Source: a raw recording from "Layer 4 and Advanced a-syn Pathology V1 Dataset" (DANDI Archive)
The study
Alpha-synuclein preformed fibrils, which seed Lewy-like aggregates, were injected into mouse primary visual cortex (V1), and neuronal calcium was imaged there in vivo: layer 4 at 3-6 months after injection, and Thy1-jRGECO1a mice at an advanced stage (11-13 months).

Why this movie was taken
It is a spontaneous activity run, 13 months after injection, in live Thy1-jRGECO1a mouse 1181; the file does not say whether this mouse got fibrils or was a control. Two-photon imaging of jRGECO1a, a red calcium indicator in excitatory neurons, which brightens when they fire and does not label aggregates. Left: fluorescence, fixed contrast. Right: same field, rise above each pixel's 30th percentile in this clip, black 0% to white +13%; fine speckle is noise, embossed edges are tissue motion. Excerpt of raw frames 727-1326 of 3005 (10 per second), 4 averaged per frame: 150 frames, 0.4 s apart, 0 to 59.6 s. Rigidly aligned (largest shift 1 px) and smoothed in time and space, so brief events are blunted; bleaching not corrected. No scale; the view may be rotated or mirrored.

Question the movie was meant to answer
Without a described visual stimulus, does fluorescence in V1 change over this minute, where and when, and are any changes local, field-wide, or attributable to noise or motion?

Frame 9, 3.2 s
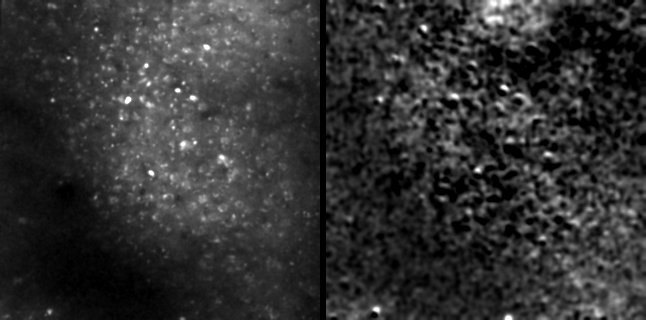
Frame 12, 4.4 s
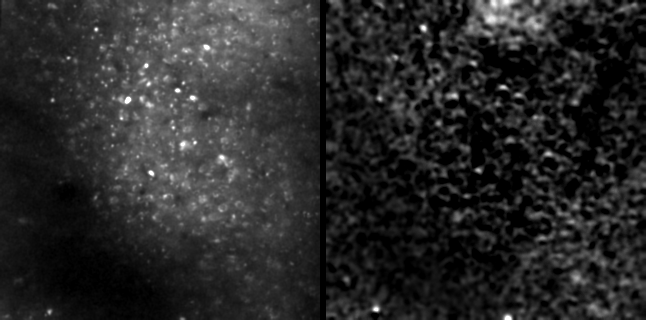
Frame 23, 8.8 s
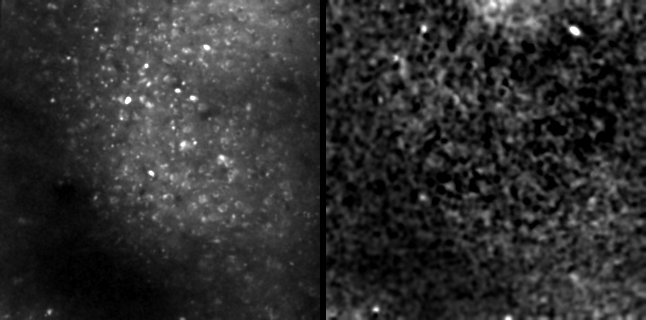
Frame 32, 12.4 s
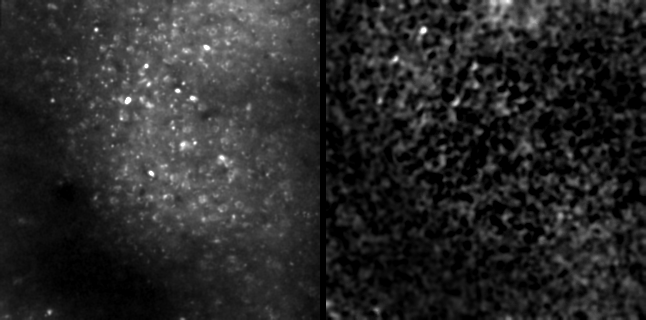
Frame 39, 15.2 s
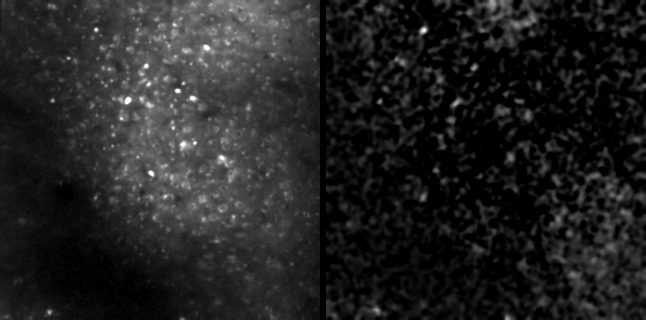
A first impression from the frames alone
A compact fluorescent body travels through the imaging plane, slows and rounds up. Seen: a spot absent at 8.0 s appears by 8.4 s, is drawn out along its path at 8.8 s, is round by 10.0 s, and is gone by 10.8 s. Its centre moves by two or more of its own widths while the bright cells nearby show almost no paired edges, so tissue motion does not carry it. At 10.0 s it sits in a zone darker than its surroundings. Established: a firing soma brightens in place. Inference: a blood-borne cell slowing along a vessel wall, a crawling autofluorescent immune cell, or debris would fit. A calcium front travelling along one process is the more unusual alternative. The dark surround could be a vessel lumen, but this is a guess. The mouse's treatment is unknown, so no link to synuclein inflammation can be made.

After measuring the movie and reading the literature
A small glowing spot glides through brain tissue
Once in a minute of brain imaging, a small glowing spot shifted along a dark channel in mouse visual cortex and vanished within about 1.6 seconds; a cell carried in a tiny blood vessel is the likeliest cause, but no vessel dye was used to prove it.

What decides this case is missing: there is no vessel dye, no unaveraged 10 Hz movie, no second colour and no scale. What follows rests on 1 event in 6 movies.

The first reader saw a compact spot move, and the pixels agree. It is absent in frame 21, present in frames 22-27 and gone in frame 28. Because the movie blends frames, this is four 0.4 s blocks, about 1.6 s. The centre advances 4.3, 2.1 and 1.6 px, about three of its widths, while tissue moves 0.12 px or less. It starts drawn out, becomes compact, then broadens. Averaging explains at least part of the first streak, but cannot shift a centre by 8 px.

Is it one body or several sites flashing in turn? One or two fixed sites fail. Three or four come close, and four fit as well in raw terms but need 36 parameters, not 24; a moving body is preferred once parameters are penalised. I first counted the quick darkening behind the spot as strong evidence against calcium. It is not: 5 of 5 brightening sites, presumed neurons, in another movie fade nearly as fast in this display, and only the first path point is clearly quicker. Its light is not constant either: it falls by a third and recovers, which a plain gliding body does not predict. I hold a moving body at 0.88.

Is it in a vessel? The path lies in a dark channel that runs back to a wider dark band and forward to a dark hole, and the channel is there in 1 of 1 same-field run. The evidence is moderate: the measured track alone gives p=0.07 against random lines and 0.025 against nearby ones; extended backwards 14 px and forwards 4 px it reaches 0.016 for the mean. Further forward the line meets bright tissue, so the vessel would have to turn out of the plane at the hole. I infer a microvessel and a slow blood-borne body, perhaps a leukocyte or a fragment. The slowing may be projection.

The event is rare: a detector that recovered 99 of 100 synthetic copies in the five other movies found none there.

The record mentions nothing like it, and I could not find the paper. The nearest known work is labelled leukocytes in cortical vessels, in one plane for 0.5-1 s when flowing and 2.3-20 s when rolling (PMC9128835). What remains is a single unlabelled sighting in a Thy1-jRGECO1a mouse. That the cell carries the indicator, as blood cells do in thy1GFP-M mice (PMC3567047), is untested. Treatment is unknown, so nothing about synuclein follows. The practical lesson, an inference, is that a passing body could be mistaken for a calcium transient.

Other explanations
1. Fixed spots lighting in turn, or a calcium front (0.10). For: 3 fixed spots with the same mixing reach chi2/N 1.436 (27 parameters) and 4 reach 1.317 (36), against 1.329 (24) for a moving body; body-free windows give 1.02-1.32, so on raw fit 4 spots are as good. Also, 5 of 5 brightening sites, presumed neurons, measured in movie rec_16238657 fade nearly as fast in this display: 0.59-0.72, then 0.19-0.34 of peak one and two frames after it, against 0.49-0.83, then 0.00-0.27 along the body's path. Only the first path point (0.00 at two frames, against 0.19 or more) is clearly faster. So 'dark once passed' is weak evidence. Against: 1 and 2 spots fail; the 4-spot fit is just the path cut into steps; the spots would lie in line in a dark channel.
2. Crawling or perivascular immune cell (0.05). Against: speed is hundreds of um per minute even at 1 um per px. A perivascular space cannot be told from a lumen.
3. Cell fragment, platelet clump or debris in blood (0.2, inside the vessel reading). For: narrow width, roughly 3-5 um with blur. Nothing decisive either way.
4. Tissue motion, noise or display artefact (<0.01): motion 0.12 px or less, Z 36.5, seen in the left panel.
5. Debris above the window (0.02). Against: sharp focus.

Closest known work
Nearest: PMC9128835 (passages read), anti-CD45.2-labelled leukocytes in mouse cortical vessels, which deform in capillaries and stay in one plane 0.5-1 s (flowing) or 2.3-20 s (rolling). Same: dwell time and behaviour. Differs: deliberate leukocyte label and known vessels. What is left as new is only that one such body can appear unlabelled in a Thy1-jRGECO1a recording.
PMC3567047 (passages read): thy1GFP-M mice have GFP+ dendritic cells in blood, carried or rolling in meningeal vessels. Same: a Thy1 reporter with fluorescent non-neuronal cells in vessels. Differs: GFP, another line, surface vessels.
PMC10495839 (passages read): brief capillary stalls, mostly under 8 s, more frequent in 14-month-old mice. Differs: dye-based flow, no body tracked.
PMC6181368 (word search): Thy1-jRGECO1a lines; the passages returned report lysosomal accumulation and no blood cells.
PMC8962364 (passages read): leukocyte plugging after pericyte loss; background.
PMC8643497 (word search): cortical circuits after synuclein seeding; only reference-list hits.
PMC6889316 (abstract opening only, not opened): fibrils alter peripheral immune profiles; treatment unknown here, so no link.

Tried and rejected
- Right-panel tracking: saturated and smoothed.
- Sequential unmixing: noise amplified (alt25); replaced by a joint fit.
- Constant flux with defocus, which I first claimed: flux is not constant, so downgraded to a suggestion.
- 'Each place goes dark after passage' as proof against calcium: withdrawn, since 5 of 5 sites presumed neuronal fade nearly as fast.
- Forward vessel extension beyond the hole: meets bright tissue.
- Plug or dilation: no lasting darkness change at the start point or the hole (0.877 to 0.869; 0.791 to 0.788).
- A brief rise near (250,278), frames 3-5, moves at most 1.9 px.
- Scale from cell rings: inconsistent.
- Raw 10 Hz frames and the rest of the recording: not available.

